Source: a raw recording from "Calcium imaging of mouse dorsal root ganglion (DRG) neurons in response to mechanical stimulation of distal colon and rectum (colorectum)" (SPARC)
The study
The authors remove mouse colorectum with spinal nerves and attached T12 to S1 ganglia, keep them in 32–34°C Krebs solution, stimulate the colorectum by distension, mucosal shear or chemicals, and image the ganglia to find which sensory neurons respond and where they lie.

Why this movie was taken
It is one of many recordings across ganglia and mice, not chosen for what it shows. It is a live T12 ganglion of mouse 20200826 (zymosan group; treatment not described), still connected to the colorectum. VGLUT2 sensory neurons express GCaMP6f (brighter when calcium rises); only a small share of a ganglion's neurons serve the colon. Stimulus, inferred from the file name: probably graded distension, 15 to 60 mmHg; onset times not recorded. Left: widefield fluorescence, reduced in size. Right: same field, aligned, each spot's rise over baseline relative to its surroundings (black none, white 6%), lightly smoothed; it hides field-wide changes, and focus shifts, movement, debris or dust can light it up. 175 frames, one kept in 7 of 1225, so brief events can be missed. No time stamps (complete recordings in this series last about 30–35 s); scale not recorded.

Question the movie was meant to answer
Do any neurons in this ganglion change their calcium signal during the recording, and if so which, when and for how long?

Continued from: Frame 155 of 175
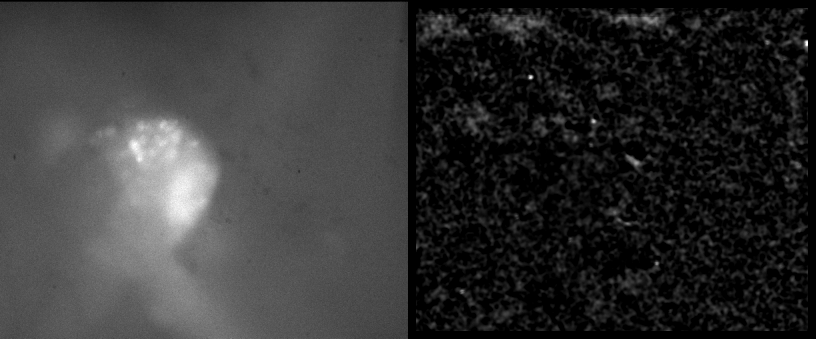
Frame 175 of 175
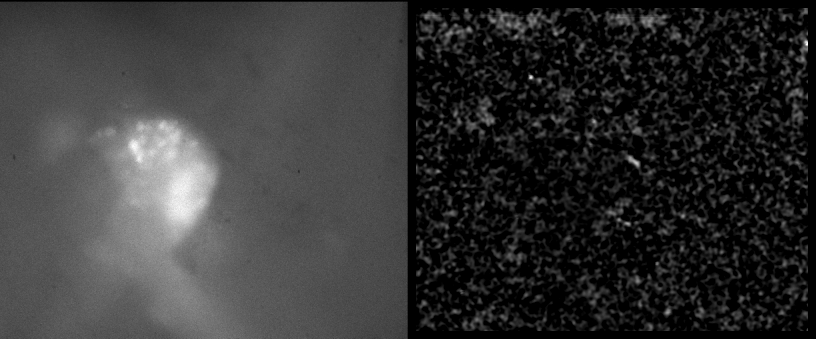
The sensory neurons finish the recording without a convincing calcium response, after roughly another 4 s at rest if it has the usual length. The ganglion stays within a small fraction of a soma diameter of its resting place. The resolved somata keep their relative brightness; over the whole recording nearly all of them have dimmed by about 7 to 9%, in step with the field, as bleaching would do. The rim signal remains a narrow sliver, never a rounded soma. The extra grain of the last frame resembles that of the first and probably reflects less smoothing at the recording's ends, because the tissue does not move.

Over the whole recording, then, the ganglion is pulled four times, further each time, for 4 to 5 s each, probably by graded colon distension, and no identifiable neuron is visibly recruited. In other mouse work, stretch-sensitive muscular afferents make up about 10% of mechanosensitive fibres in the splanchnic pathway, which thoracolumbar ganglia supply, against 21% in the pelvic one (PMC6288476), so silence here is unsurprising. It does not prove insensitivity: weak, brief or deep firing could be missed.

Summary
The T12 ganglion houses sensory cell bodies whose peripheral axons run toward the gut. In colon afferents, stretch opens mechanically gated channels; spikes reaching the soma admit calcium, which GCaMP6f reports. Here that chain produces no convincing signal. The resolved somata hold their relative brightness while nearly all dim by about 7–9% with the field, as bleaching would do.

What changes is the ganglion's position, and it changes in a staircase. Four times it is displaced in the same direction, at frames 8, 41, 74 and 106, held for about 24 kept frames and released. The displacements grow from a little over half to just over one soma diameter (ratios about 1 : 1.3 : 1.5 : 1.9). Between them it returns to, or within a fifth of a soma diameter of, its start, and it rests there from about frame 135. At the usual length (30–35 s) each hold lasts 4–5 s, near the 5 s steps of 15, 30, 45 and 60 mmHg used in an earlier preparation of this kind (PMC6513768). The movement is therefore probably a mechanical trace of graded distension.

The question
No neuron visibly changes its calcium signal in a way I can separate from movement, so I can name no responder, onset or duration. The answer is a fairly firm negative for large responses: a soma-sized transient of about 8–12% over the local glow should have stood out in most places, one of about 3% would not, and the brightest somata are clipped during the first step. The same approach does find responding somata in a distended S1 ganglion of this series, so the method can see them. The best candidate, the outer-rim wedge (frames 77 and 110), grows with each step as a stretch afferent would. But it sits on a dark mark that shifts with the dust rather than with the tissue, follows displacement without lag, and has a paired loss beside it; it is probably an optical mark. The staircase gives probable pressure timing, so the resolved somata were probably silent through all four steps. Deep, blurred or weakly firing cells remain untested.

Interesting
1. The ganglion's displacement probably reports colon distension. Other recordings labelled as distension move in similar four-step staircases at nearly the same times, including a second focal plane of this ganglion, whereas two mucosal-shear recordings show no such staircase. I am confident of the movement and fairly confident of its cause; spontaneous gut contraction would not keep this timing. Recording pressure alongside displacement, and repeating with the nerve slackened, would test it.

2. No resolved soma responds or fires spontaneously, although this is a zymosan-group mouse and inflammation often raises afferent excitability in other work. Few T12 somata may serve the distal colon, or these may be high-threshold, silent or unhealthy. My confidence is moderate for large transients and low for single spikes. Nerve stimulation and a final potassium challenge would show whether these neurons can respond; retrograde labelling from the colon would show which should.

3. A few somata stay strikingly bright. They may express more GCaMP, hold raised resting calcium, lie closer to focus or be damaged. Their lack of change is fairly clear after the first step; the cause is not. Calcium-lifetime imaging, optical sectioning and a viability dye could separate these.

